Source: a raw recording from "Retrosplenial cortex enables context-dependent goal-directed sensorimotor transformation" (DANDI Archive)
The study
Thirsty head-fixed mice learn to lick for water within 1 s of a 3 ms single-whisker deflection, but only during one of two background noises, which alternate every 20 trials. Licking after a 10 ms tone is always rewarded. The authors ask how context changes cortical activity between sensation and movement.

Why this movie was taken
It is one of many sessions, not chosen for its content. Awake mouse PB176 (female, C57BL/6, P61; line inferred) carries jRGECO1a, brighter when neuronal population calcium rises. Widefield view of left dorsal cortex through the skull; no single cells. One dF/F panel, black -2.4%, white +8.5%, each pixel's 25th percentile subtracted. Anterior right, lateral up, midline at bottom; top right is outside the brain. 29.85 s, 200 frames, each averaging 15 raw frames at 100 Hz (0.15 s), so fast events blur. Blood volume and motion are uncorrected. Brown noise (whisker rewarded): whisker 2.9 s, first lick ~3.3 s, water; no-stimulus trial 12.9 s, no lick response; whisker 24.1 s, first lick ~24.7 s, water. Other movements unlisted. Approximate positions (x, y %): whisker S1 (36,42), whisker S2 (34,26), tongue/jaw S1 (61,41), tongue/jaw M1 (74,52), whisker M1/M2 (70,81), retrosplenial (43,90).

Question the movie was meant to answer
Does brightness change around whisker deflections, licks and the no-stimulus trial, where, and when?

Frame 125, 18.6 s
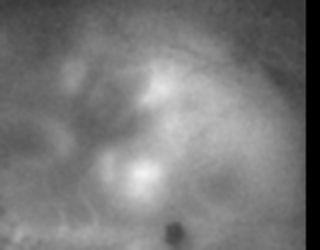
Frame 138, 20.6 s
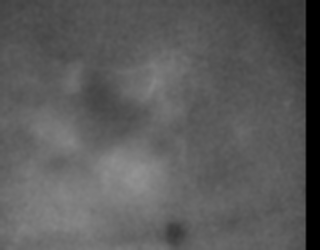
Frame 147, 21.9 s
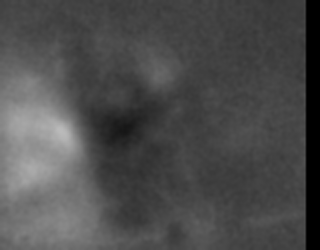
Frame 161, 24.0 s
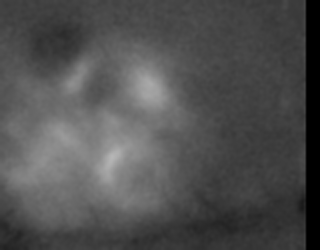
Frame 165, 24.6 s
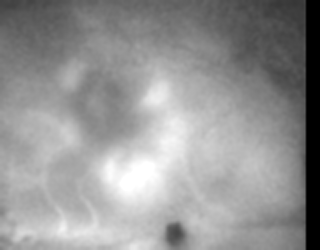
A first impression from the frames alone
An unlisted event at 18.6-18.75 s closely resembles the second lick trial (24.6-25.5 s), which looks less like the first lick trial. At 18.6-18.75 s and again at 24.6-25.5 s the same mosaic appears: a limb/trunk focus with a small posterior satellite, a nose or lip focus, a compact lateral focus just behind whisker S2, a smooth frontal fan, and a relative low over whisker S1. The first lick frame (3.3 s) differs. Visual cortex is strong, limb/trunk is one rounded focus, and two separate foci flank tongue/jaw S1. By inference, the lick-time map is mostly a stereotyped whole-body movement or arousal state that can run without a listed touch or lick. Alternatively, the 18.6 s event was an unlisted spontaneous lick attempt. In either case, lick-aligned averages could mistake this state for sensorimotor transformation.

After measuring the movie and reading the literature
A lick-like brain pattern without a listed lick
In one clip from one thirsty mouse, the brain surface briefly lit up between trials in nearly the pattern seen at one of its two licks for water, perhaps because the mouse made a similar movement that was not recorded for us.

The decisive test, what the mouse was doing at 18-20 s, could not be run: no lick sensor or video was available. What follows concerns one event and two lick trials in one clip.

Between the trials the dorsal cortex lit up with no listed touch, tone or lick. Limb/trunk cortex with a small posterior satellite, a nose/lip focus, a focus behind whisker S2 and the frontal region were bright; whisker cortex was relatively dark. The map matches the second lick trial (0.92) better than the first lick trial matches the second (0.88), and matches the first trial at only 0.69. The whole-map order survives band-passing, baseline subtraction and masking of saturation and medial vessels. Against arbitrary unlisted templates the event stands out for the second lick but not for the first: 1 of 2.

Several results narrow this. Bright frames resemble each other anyway (median 0.67-0.71). Much of the raw lead is visual cortex, bright only in the first trial; without it the raw order reverses slightly (0.94 against 0.96), while fine structure keeps the lead (0.95 against 0.90). The first trial contains the same foci, fainter. 

Repetition is modest. A between-trial lick-like event passes both drift corrections in 1 of 4 other calcium movies and one correction in 2 more; none passes in this mouse's other session or in the tdTomato control. No between-trial event elsewhere beats lick-lick similarity (0 of 4). One of four no-lick trials in calcium movies showed a lick-like map.

The likeliest cause, inferred, is unlisted movement with arousal, possibly including lick attempts. Edge flicker rises in all three events, and the 11.2 s gap before the next trial fits, without proving, a delay under the no-lick rule. The claim that lick-time maps are mostly a body state is not shown: trial 1 opens with whisker S1/S2 and medial-frontal activity.

Could processing have made it? Averaging 15 frames blurs fast sequences and can make maps look more alike. Percentile subtraction shifts every frame by one fixed map, yet the ranking holds after baseline subtraction. Display clipping affects only the lick trials. The excerpt limits the count to three events. Blood flow is uncorrected; the mosaic is absent in one tdTomato clip, a single control.

Nearest opened paper: early-lick and hit-lick maps are similar in visual detection (PMC8186564). Related whisker work attributes most widespread delay activity to movement (PMC8285666). The source paper, in the passages read, does not describe such events and focuses on the first 120 ms. What remains new is one more instance: low interest.

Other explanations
(a) Spontaneous arousal or network event without movement, about 12%. For: wide activation. Against: body-part foci and edge flicker. Not excluded.
(b) Haemodynamic or motion artefact drawing the mosaic, about 5%. For: no correction; vessels and midline stand out in L2. Against: survives band-passing and vessel masking; tdTomato band r to these templates at most 0.24. Limits: one control clip from another mouse, whose slow drift gave own-template matches up to 0.91 and a null reaching 0.87, so my own-movie measure works poorly there.
(c) Generic similarity of bright frames and posterior-cortex state, about 8% as the whole explanation, but it carries much of the raw ranking. For: medians 0.67-0.71; the raw lead vanishes without posterior cortex. Against: band-passed fine structure keeps the lead; U exceeds the null for L2.
(d) For the L1/L2 difference: reaction time (0.4 vs 0.6 s), activity already present before the second deflection (23.85-24.0 s) and visual-cortex state, rather than two kinds of lick map; about 70%, compatible with the main explanation.

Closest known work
Nearest opened paper: PMC8186564 (passages). Widefield, visual change detection: lick-aligned responses were global, stereotyped across stimulus strengths and similar to early-lick responses. Same: lick maps recur without the target event. Differs: sensor-recorded early licks, averaged over many trials; here one event without a listed lick. Left as new: only this single instance in this dataset.
PMC7332290 (passages): cortical networks correlate with tongue, whisker and hindlimb movement; excluding hindlimb-movement trials removes part of pre-cue activity. Differs: home-cage vibration task.
PMC8285666 (passages): widespread delay activity is dominated by preparatory movement; quiet trials leave a focus around ALM. Differs: within trials.
PMC8324299 (passages): widespread movement-related activity judged non-causal. Differs: visual choice with a wheel.
PMC9671502 (search opening only): self-initiated actions. Musall et al. 2019 seen only as a citation.

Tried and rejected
Global-signal regression: three large events drive the regressor. Automatic-peak matrix: picked 20.1 s, with overlapping baselines. Cross-mouse templates: about 0.4-0.7 because functional maps are not aligned. A check's best-unlisted-frame scores: no null, and tdTomato also reached 0.91; replaced by a check, which reduced my earlier count of clear repeats from 2 of 4 to 1 of 4. First null run gave NaN; fixed in a check. The idea that licking starts alike and then diverges towards U holds in raw maps but not band-passed: dropped. Could not be run: lick sensor, video, haemodynamic correction, clustering over whole sessions. Searches in checks gave no closer case than PMC8186564.

